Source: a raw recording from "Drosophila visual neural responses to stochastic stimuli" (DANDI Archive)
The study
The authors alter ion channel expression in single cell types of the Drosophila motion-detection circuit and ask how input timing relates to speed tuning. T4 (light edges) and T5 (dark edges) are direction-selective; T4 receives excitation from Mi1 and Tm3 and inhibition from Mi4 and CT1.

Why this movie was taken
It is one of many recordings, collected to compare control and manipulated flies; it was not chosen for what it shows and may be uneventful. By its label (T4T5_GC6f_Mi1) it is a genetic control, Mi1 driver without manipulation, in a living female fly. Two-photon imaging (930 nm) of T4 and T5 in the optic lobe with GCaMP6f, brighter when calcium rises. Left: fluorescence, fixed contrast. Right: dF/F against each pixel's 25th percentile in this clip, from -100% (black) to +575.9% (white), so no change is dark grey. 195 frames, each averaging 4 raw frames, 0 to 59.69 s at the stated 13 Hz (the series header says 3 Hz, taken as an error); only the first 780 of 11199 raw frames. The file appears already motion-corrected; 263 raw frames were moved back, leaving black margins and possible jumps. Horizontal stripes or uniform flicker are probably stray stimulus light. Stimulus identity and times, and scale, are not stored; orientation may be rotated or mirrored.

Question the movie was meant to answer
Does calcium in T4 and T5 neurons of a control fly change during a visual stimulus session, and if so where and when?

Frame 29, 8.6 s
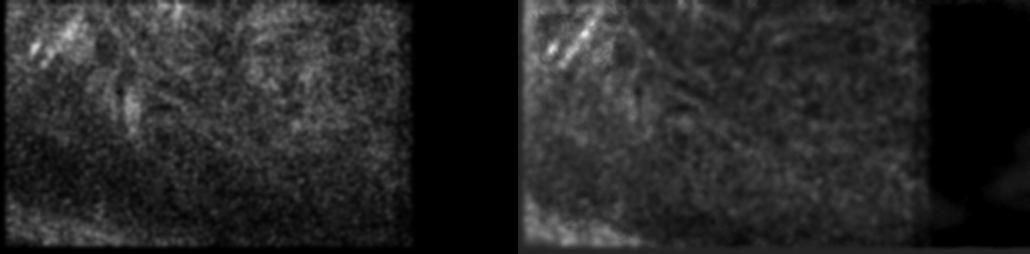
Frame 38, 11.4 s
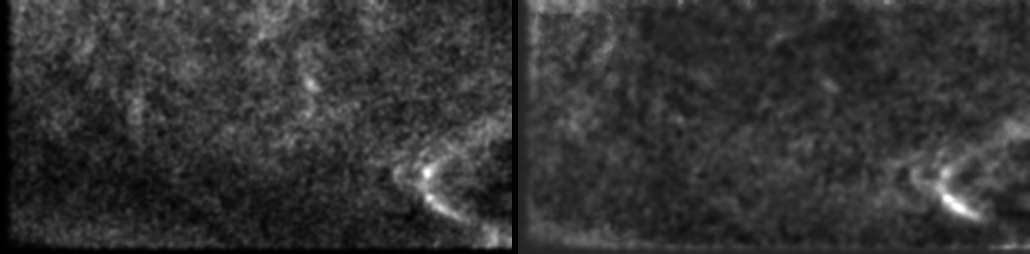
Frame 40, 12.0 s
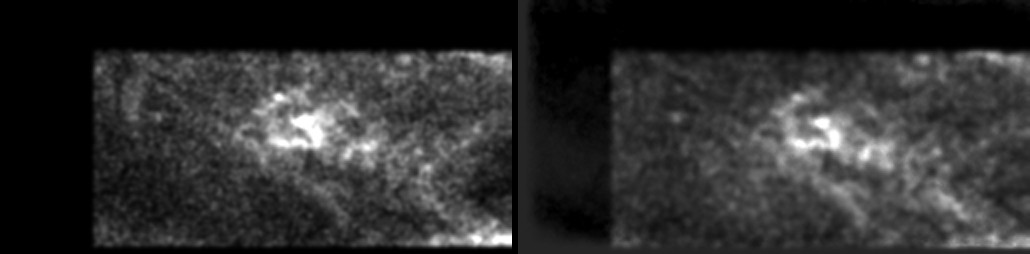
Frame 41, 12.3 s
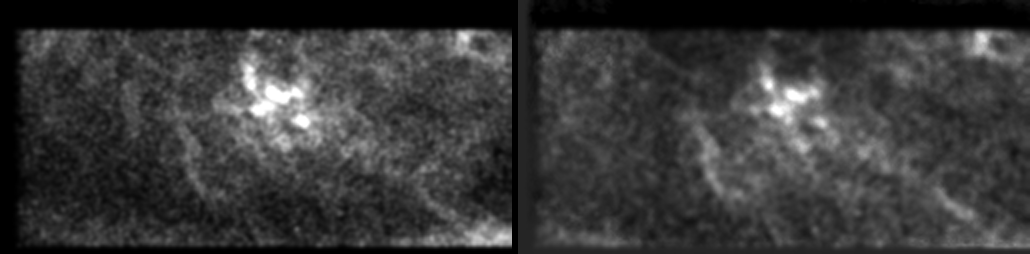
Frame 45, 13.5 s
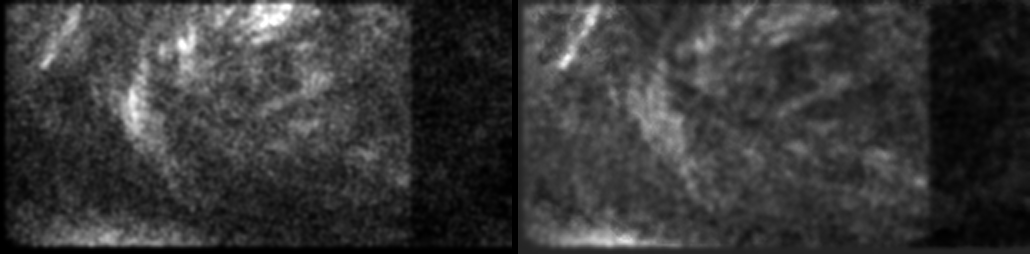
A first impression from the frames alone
Corner strands brighten at every light onset, whichever way the following wave travels. Seen (notes): the strands rise from about 8.0 s, 31.7 s and 56.3 s, roughly 24 s apart. Before the far-to-corner wave they rise about 3 s before the hook at the far margin (8.3 vs 11.4 s, and again 56.3 to 58.2 vs 59.4 s), then brighten again when that wave arrives at 12.6 to 13.8 s. Before the opposite wave they also lead. Established: in a retinotopic array the strands should be last when an edge comes from the far margin. Inference: the strands may contain fibres from cells viewing another part of the display, or give an ON-onset response separate from the position-locked response. Movement triggered by display onset is an alternative, because correction jumps begin close to 8.3 and 32.6 s.

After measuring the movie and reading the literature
Motion-cell fibres respond early when light first appears
In one control fly, fibres in a corner of the motion-sensing brain area brightened at all three times when light began to spread over a dark display, twice about three seconds before the main wave of activity began at the far side; whether this comes from reflected light or from the cells themselves is untested.

What could not be tested comes first. This recording has no stimulus times and no structural channel, the source paper could not be opened, and one prediction of my preferred explanation failed.

T4 and T5 cells form a map of visual space, so an edge should light them in order. This fly shows a right-to-left wave at about 11.4-14 s, a left-to-right wave at about 32-35.5 s, and the first beginning again at 59.4 s. The corner strands should be last in the first wave and first in the second.

They rise at 3 of 3 light starts (8.0, 31.7, 56.3 s; +81, +57, +53%). Before the right-to-left wave they lead the hook in 2 of 2 cycles by over 3 s; in the one complete cycle they fall and rise again with the wave. Before the left-to-right wave the rise merges with the wave, so 'whichever way' is not shown here. Three further peaks, one at 27.7 s in darkness, show that light onset is not their only trigger. The start of darkening is mostly hidden by black margins.

The light schedule comes from two other flies dominated by stray light: a ramp starting near 8, 32 and 56 s, so the trigger is the start of a sweeping edge, not a flash.

At 8 s the early response spreads in left-to-right order (rho 0.59 in stronger blocks), beyond the positive range of 70 control windows, which also reach -0.53. At 56 s the result depends on the window. In rec_15983312, 92 of 544 blocks respond at all three light starts and the active patch repeats one path for both directions. rec_15982413 has 3 blocks and rec_15983199, the same genotype, has none; two movies are untestable.

Indirect light on a dark screen explains a fixed path best (about 40%), and display reflections are documented. Against it, no mirror wave follows at 35.5-38 s, and the response in rec_15983312 is equally strong for both directions. An intrinsic T4 onset response (27%) conflicts with weak flash responses in control flies in PMC13211874. A second viewing position (18%) remains open in this fly. Movement (10%) is less likely: a small margin coincides with the 8.0 s rise, but none with those at 31.7 and 56.3 s.

Averaging, margins and the short excerpt blur timing and hide frames, but are unlikely to create the strand rises. The deciding test is the remaining raw frames with stimulus times, and an edge shown with the opposite screen covered.

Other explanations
1. Intrinsic ON-onset response of T4, about 27%. For: same cells at each light start in rec_15983312. Against: the patch moves rather than flashing on; control T4/T5 'hardly responded' to full-field flashes in PMC13211874; 0 of 544 blocks in rec_15983199.
2. Fibres viewing another part of the display, about 18%. For: the plane contains several sets of processes, and in this fly only one direction has a separable early peak, so this is not excluded here. Against: in rec_15983312 the same patch comes first for both opposite sweeps.
3. Movement, focus or registration, about 10%. For: a small right margin (18-19 px) appears at 8.0-8.3 s, in the same frame as the first rise; large jumps follow at 8.6 and 32.6 s; residual shifts of a few px. Against: no new margin at 31.69 or 56.31 s; sharpness unchanged (0.090/0.088; 0.092/0.090). Activity-driven mis-registration has weak support (rho 0.16).
4. Spontaneous or unrelated activity, about 5%. For: three other peaks. Against: 3 of 3 light starts matched here.

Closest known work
Nearest opened: PMC13211874. GCaMP6f in T4/T5 terminals; controls hardly respond to full-field flashes, and blocking C2 or C3 gives strong T4 ON-onset responses. Same: cells, indicator, light onset. Differs: here a local response in an unmanipulated control, to the start of a sweeping edge. Left as new: only that local, fixed-order early response.
PMC11025907 (opened): specular reflection, light bleeding in rear-projection screens and indirect brightening of shaded areas. Same: proposed optical cause. Differs: no T4/T5 ghost response in the passages read.
PMC5047565 (opened): topographic T4/T5 terminal maps. Same: retinotopy. Differs: no early onset component in the passages read.
PMC7864920 (not opened, abstract only): display reflections alter zebrafish visual calcium responses. Same: optical ghost in calcium data. Differs: aquatic.

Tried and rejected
Stray light in the main movie as a clock: no tissue-free area. Detector stray light as the signal: rejected by shape and time course. Mirror wave in the second half of the left-to-right sweep: tested, not found. Activity-driven registration jumps: weak (rho 0.16). Small-shift measurement: an imposed shift was recovered to about 2 px, but frame scatter is several px, so only large movement is excluded. Source paper and rig searches: nothing.
Data handling: four-frame averaging (0.31 s) limits onset timing to about one frame and blends differently shifted raw frames (frames 39 and 195). Moved-back frames hide 45 of 195 frames in the strand ROI, mostly at 15-24 and 35-44.6 s, so other peaks may be missed. The 60 s excerpt gives only two far-to-corner cycles, the second cut at 59.7 s. None of these is likely to create strand-shaped rises at 31.7 and 56.3 s, when no new margin appears; at 8.0 s a margin does appear.

